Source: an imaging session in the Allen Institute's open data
# A somatostatin cell in area AL that skips two pictures, and one that fills the gaps

A mouse runs on a disc while eight photographs flash in front of it. In its anterolateral visual area (AL), one inhibitory neuron responds to six of the photographs and stays at rest for the other two. Three neighbours have preferences of their own, yet each answers those two weakly or late. A fifth cell responds when a picture disappears. A sixth is active when the mouse runs and the screen is blank. A seventh sits out the whole hour of photographs and then fires at the same moment in every showing of a film.

All of these cells carry the genetic label for somatostatin (Sst) interneurons, and all lie in one small field of view. Sst inhibition is often modelled as one signal that tracks the summed activity of nearby cortex. In this patch of one mouse it is divided by picture, by moment and by what the animal is doing.

## The circuit and the experiment

Other work has shown that Sst cells collect excitation from surrounding pyramidal neurons and inhibit their dendrites, where input from other areas arrives. They also inhibit, and are inhibited by, interneurons that express vasoactive intestinal peptide (VIP). In primary visual cortex the two classes are complementary, with VIP cells favouring weak stimuli and Sst cells strong ones (Millman et al., 2020, eLife). AL is a higher visual area that receives input from primary visual cortex and from the pulvinar nucleus of the thalamus.

The Allen Institute imaged nine labelled cells, 283 micrometres deep, about eleven times a second, using the calcium indicator GCaMP6f. The mouse, a male of nearly six months, had been trained to lick when a repeating picture changed. On this day the spout was withdrawn and it only watched. It had seen the day's picture set in just one earlier session.

Each picture appeared for 250 ms, followed by 500 ms of grey, and typically repeated about twelve times before another took over. The hour held 4,605 flashes, 352 changes and 195 omitted flashes. Five minutes of grey screen came before and after, and ten showings of a 30-second film ended the session. The mouse ran 79% of the time, typically at 45 cm/s.

Activity is given as percent above a cell's resting fluorescence, after removing the glow of the surrounding tissue. On average that glow began rising about 50 ms after a picture appeared, so the stimulus and imaging clocks agree. Seven cells gave clear signals: four onset cells (A to D), an offset cell, a gap cell and a film cell. The other two were faint and only weakly modulated.

## One cell skips two pictures, and three answer them late

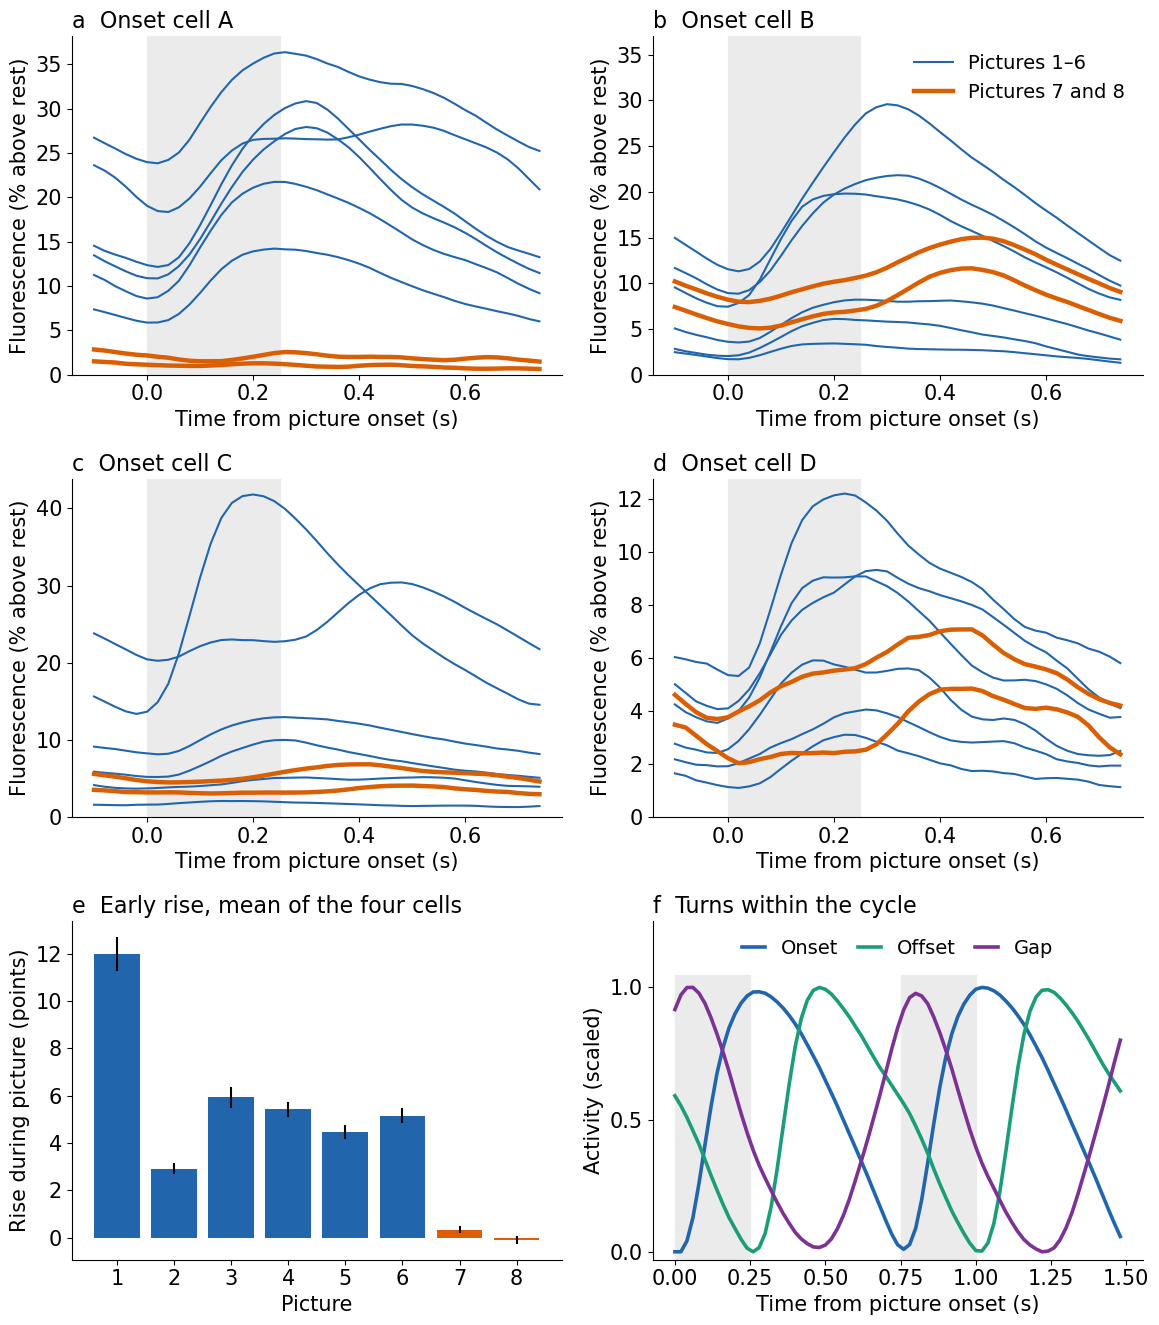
Onset cell A averaged 22% above rest during six of the pictures, ranging from 11% to 33%. During the remaining two, here called pictures 7 and 8, it averaged 1% (panel a; grey bands mark the picture). Given one run of repeats from each group, it was more active in the run from the six 99.6% of the time.

The other onset cells also responded little to these two while the picture was on the screen. Together the four rose by 5.7 percentage points during a flash of pictures 1 to 6, and by 0.2 during pictures 7 and 8 (panel e). The difference held in both halves of the hour, and whether the mouse ran or stood. Only cell A set the pair clearly apart, however. Each of the others began about as weakly for one or two of the six.

Cells B and D, and more faintly C, did respond to the pair, but peaked after the picture had gone (panels b to d). Cell B reached half its rise at about 300 ms, against 90 to 160 ms for the other six. Over the whole cycle, pictures 7 and 8 ranked in the middle for both B and D.

Otherwise the cells disagreed about pictures, with correlations between their preferences ranging from −0.64 to 0.61. The nine cells identified the picture on 63% of held-out single flashes, against a chance level of 12.5%. Their average signal managed only 27%. In the onset and offset cells, the stimulus sequence predicted 20–61% of the variance in held-out activity. Running, pupil size, eye position and brain motion together predicted 1–6%. Running raised their activity 1.1 to 1.6 times and left their preferences largely intact.

What sets the two pictures apart? As I recall the Allen design, exactly these two were carried over from the training set, which would make them long familiar and the other six nearly new. The session's records do not confirm this. If it is right, these cells respond to old pictures late or not at all. That would contrast with layer 4 of primary visual cortex, where Sst cells respond more to a familiar grating (Hayden et al., 2021, Journal of Neuroscience). One possible mechanism is inheritance, since familiar pictures evoke less activity in excitatory cells (Garrett et al., 2020, eLife).

This reading is a hypothesis. Any named pair would come last by chance one time in 28, and the two pictures may simply lack features that drive this patch of cortex at onset.

## The cells take turns within each flash

The six rhythmically active cells covered the whole 750 ms cycle (panel f above). Averaged over pictures, onset cells C and D reached half their rise about 100 ms after a picture appeared, and A and B at about 130 ms. The offset cell followed at 380 ms, which is 130 ms after the picture vanished. The gap cell came last, at 660 ms, and peaked just after the next picture arrived. These are calcium times, which trail the spikes.

The offset cell was highly selective. It averaged 28% for picture 5 and no more than 7% for any other. Its response needed a picture to end: on the 24 occasions when picture 5 was omitted, no rise came at the usual time. It probably draws on excitatory cells that respond to the removal of some feature, or it rebounds from inhibition that this picture recruits.

Repetition shifted the balance between the turns. Each onset cell was 1.6 to 1.8 times as active in the first two flashes of a picture as in the eighth to tenth. The decline was gradual, and the second flash was about as effective as the first. This looks like adaptation of their excitatory inputs over several seconds. The offset cell did not weaken. Its level for picture 5 climbed from 17% to 28%, but mostly in the second half hour and partly through leftover calcium: the fresh rise on each flash grew in only 26 of 44 runs of repeats. Both weakening and strengthening responses are known among interneurons of primary visual cortex (Heintz et al., 2022, Nature Communications), but only the weakening is secure here.

## One cell is driven by running and suppressed by pictures

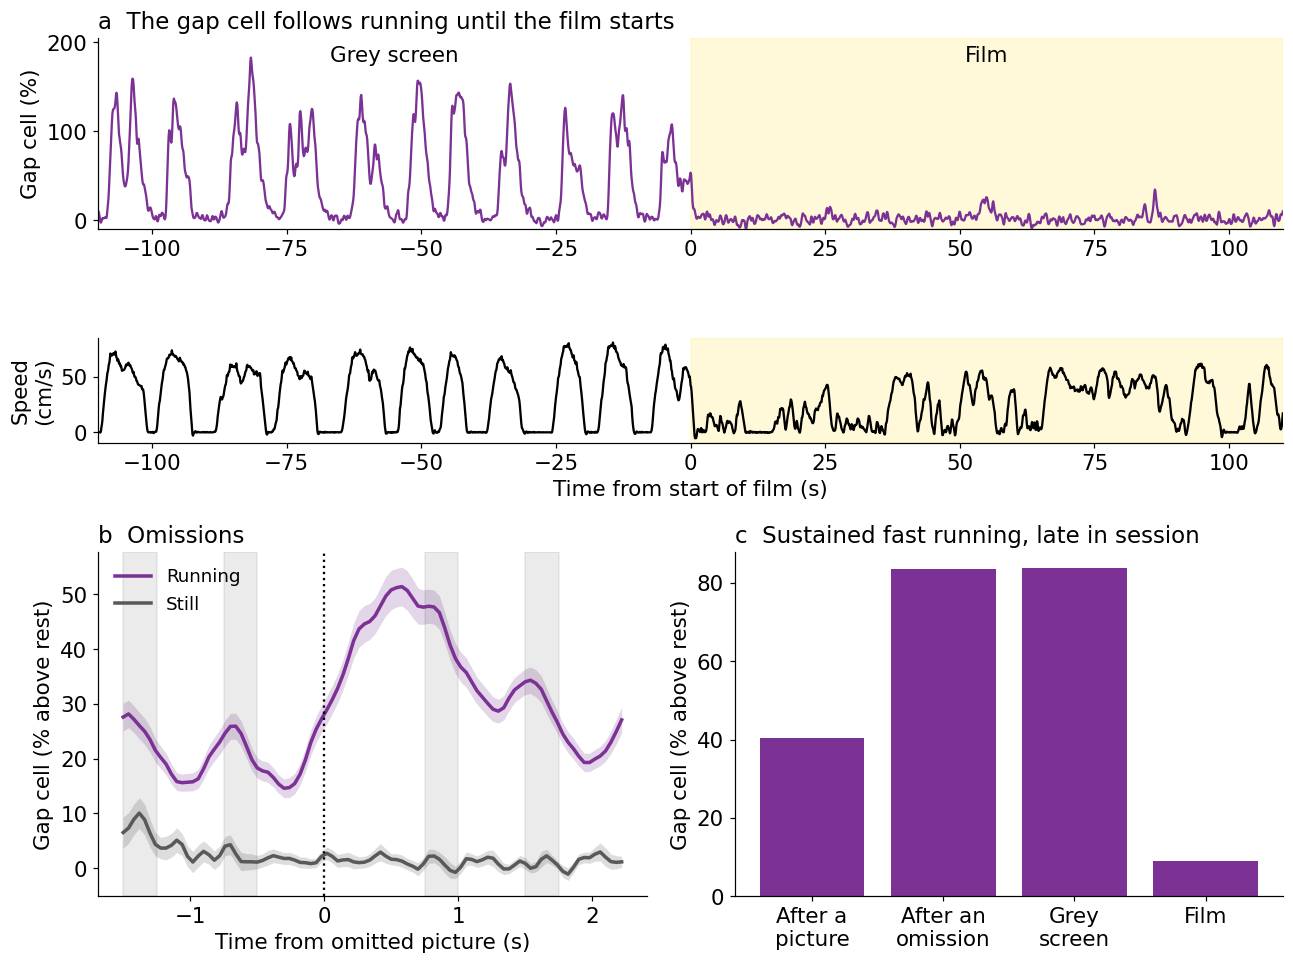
The gap cell reversed its neighbours' priorities. Running predicted 41% of its held-out variance during the pictures, the stimulus sequence 10% and pupil size 5%. Brain motion added nothing once running was known. On the closing grey screen the cell rose and fell with each bout of running. When the film began it went almost silent (panel a), breaking through later in a few bursts at speeds above 60 cm/s. During sustained fast running it averaged 84% on the closing grey and 9% during the film, at nearly the same speeds of 54 and 53 cm/s.

It was also the only cell strongly activated by a missing picture. In 127 omissions while the mouse ran, it reached 48%, compared with 20% at the same point after an ordinary flash. In 29 omissions while the mouse stood still, it stayed at 1% (panel b). Omissions barely changed the mouse's speed. The onset cells simply decayed towards rest.

A cell that ramps up before each picture and surges when one fails to arrive might seem to signal expectation. A simpler account fits. During fast running in the last quarter hour of pictures, the cell reached 83% after an omission (19 cases, standard error 9). That matches the 84% it held on the closing grey, when no picture was due (panel c). Running probably supplies a steady drive, each picture interrupts it, and an omission lets the recovery finish. The match was looser early on, at 40% after nine omissions against 28% on the opening grey, so some expectation signal remains possible.

Ramps between pictures and during omissions are a known signature of VIP cells viewing familiar images, although those cells also ramp in stationary mice (Garrett et al., 2020). In primary visual cortex, running commonly activates Sst cells on a grey screen and strengthens their responses to large stimuli (Dipoppa et al., 2018, Neuron). What sets the gap cell apart is its suppression by pictures. It may belong to a distinct subtype, since Sst subtypes differ in whether running activates them (Bugeon et al., 2022, Nature). It may also be mislabelled: in this mouse line roughly 6–10% of labelled cells in most layers are fast-spiking parvalbumin neurons (Hu et al., 2013, Frontiers in Neural Circuits).

The source of its suppression is unknown. The recorded onset cells are unlikely to be the whole answer, because picture 8 gave them no early response and still held the gap cell near its lowest level.

## Eye movements recruit some onset cells

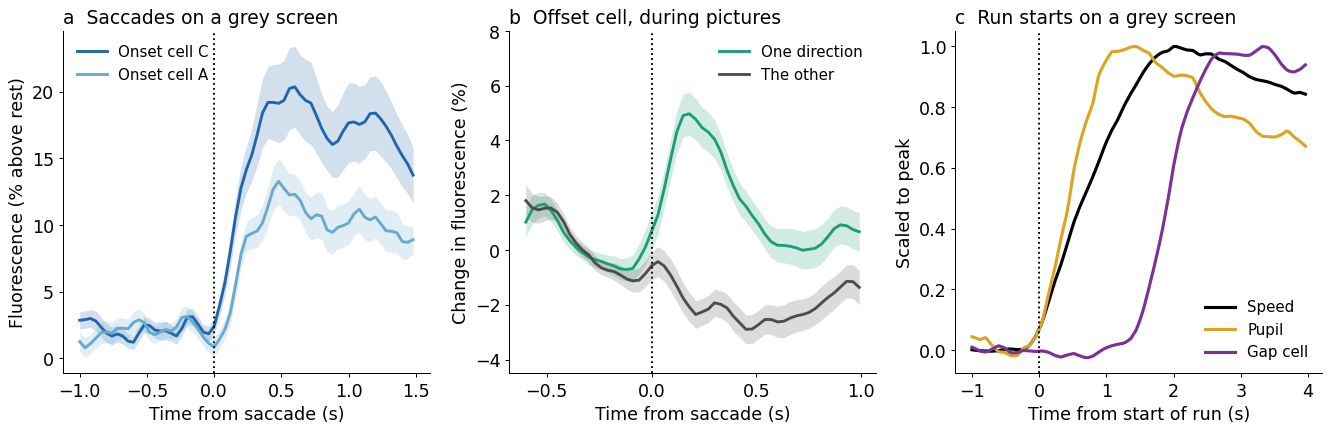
The mouse made about 660 detectable saccades, the quick jumps of the eye, and they were tied to locomotion. Of 122 starts from rest, 69% fell within half a second of a saccade, compared with 14% of random moments.

On the grey screen, 66 saccades that followed a period of steady gaze raised cell C by 13 points and cell A by 7, with half the rise complete in about 200 ms (panel a). Both effects exceeded those at random times (p < 0.001), while B and D barely moved. Between the opening and closing grey periods the response shrank from 22 to 4 points in cell C, which drifted out of focus, and from 11 to 3 in cell A. Of cell C's 27 large transients on grey, nearly all in the opening period, 25 peaked within a second after a saccade, where about one in five would be expected.

Running did not explain this. Forty-nine sharp accelerations accompanied by a saccade raised cells C and A by 17 and 9 points. Twenty-five similar accelerations without one raised neither.

The offset cell distinguished the direction of the movement. During the pictures it rose by 3.2 points after saccades one way and fell by 2.2 after saccades the other way (panel b). The same pattern appeared more weakly on grey, at +1.2 and −1.3. The first kind came mostly near standstill, and the second usually returned the eye about a second later, as the mouse sped up. The difference persisted when both occurred at low speed, but part of the fall is decay from the preceding rise: after steady gaze it was only 0.8 points.

In primary visual cortex, the pulvinar delivers a direction-specific, non-visual signal with each saccade (Miura and Scanziani, 2022, Nature). A similar input could reach these cells in AL and briefly change dendritic inhibition whenever the gaze shifts. The screen was lit, however, so its edges moving across the retina are an equally live explanation.

## The running signal arrives more than a second late

The start of a run unfolded in a consistent order (panel c above). Across 23 starts on the grey screen, nearly all late in the session, the pupil reached half its dilation at 0.5 s and speed reached half its peak at 0.7 s. The gap cell stayed flat for over a second and reached half its peak only at 2.0 s. Across 89 starts during the pictures, its half-rise time was again 2.0 s.

The indicator is too fast to account for this, since the same cell followed every 750 ms picture cycle. Nor was the cell just waiting for a high speed. At 50 to 60 cm/s on the closing grey, it averaged 20% while the mouse accelerated and 75% at a steady pace. One guess is a slow modulatory drive, perhaps from acetylcholine, which can excite Sst cells. Another is that a burst of local activity at the start of a run inhibits the cell, as pictures do. Saccades are not required, since the few starts without one were at least as slow. In either case its targets would receive its inhibition during established running and be spared at the outset.

## A silent hour does not mean an unresponsive cell

The film cell produced one transient above 25% in the whole hour of pictures and none in ten minutes of grey. In five minutes of film it produced 25. Its main response came about 28.6 s into the clip on all ten showings, lasted about a second and peaked between 79% and 227%. The peaks all fell within half a second of each other, while running speed at that moment ranged from 1 to 48 cm/s. Its time course correlated at 0.85 between showings, the highest of any cell; onset cells A to C reached about 0.7.

The cell came into better focus over the session, but it was already as bright in the last part of the picture hour as during the film. The offset cell showed the opposite pattern, with 197 large transients during the pictures and none during the film.

Such sparseness suggests that some Sst cells draw on a narrowly tuned set of inputs, or need strong sustained excitation before they fire enough to be seen. The film cell may require visual motion, which still pictures lack, though this was not tested.

## Two other pictures stop the mouse

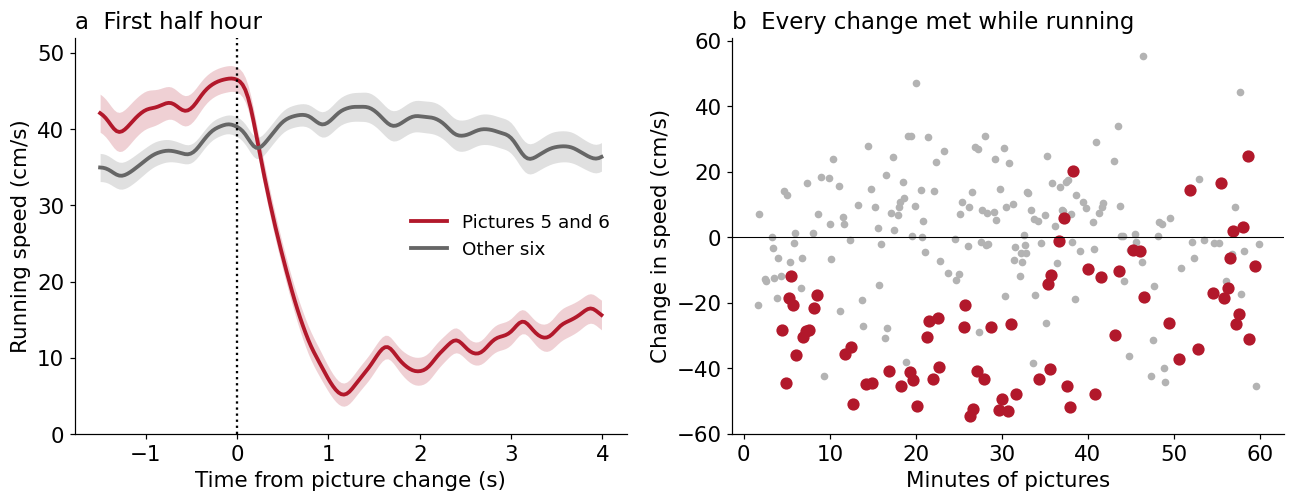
Although no reward was available, the mouse did not treat the pictures alike. In the first half hour, a change to picture 5 or 6 cut its speed by more than half on 32 of the 35 occasions when it was running. Mean speed fell from 45 to 9 cm/s, and the slowing began within about 200 ms. Changes to the other six pictures had this effect on only 11 of 89 occasions. In the second half hour the braking faded to 13 of 36. Averaged over all changes, running or not, speed altered by less than 1 cm/s, which hides the effect entirely.

The braking could be a defensive or orienting reaction that habituates, or a remnant of the trained habit of responding to changes. The onset cells do not appear to signal it. Over the first second or so after a change, picture 6 drove them most and picture 5 least among pictures 1 to 6, yet both stopped the mouse. Cell A responded to picture 6 about equally whether or not the mouse braked, at 55% and 49%. Cell C responded more on braking trials, but those came earlier, when it was in better focus. The decision to stop probably depends on other circuits. It still feeds back on this one, because a picture that halts the mouse also removes the gap cell's drive.

## What this patch suggests

These are nine cells in one mouse, and the offset, gap and film types each rest on one neuron. The offset cell touches a bright neighbour that may contribute to its signal. The focal plane also drifted, making some cells severalfold brighter at rest and others dimmer. Slow trends, including a threefold growth in the gap cell's running signal, therefore cannot be read as learning. The main findings rest on interleaved or closely neighbouring periods.

Within those limits, the cells acted largely independently. Once stimulus and behaviour were accounted for, no pair correlated above 0.16 from moment to moment. Nearby pyramidal neurons are probably exposed to several separate streams of inhibition: one at the arrival of certain pictures and after saccades, one at a picture's end, and one during running through an empty scene. Whether those streams reach the same dendrites or different ones remains unknown.

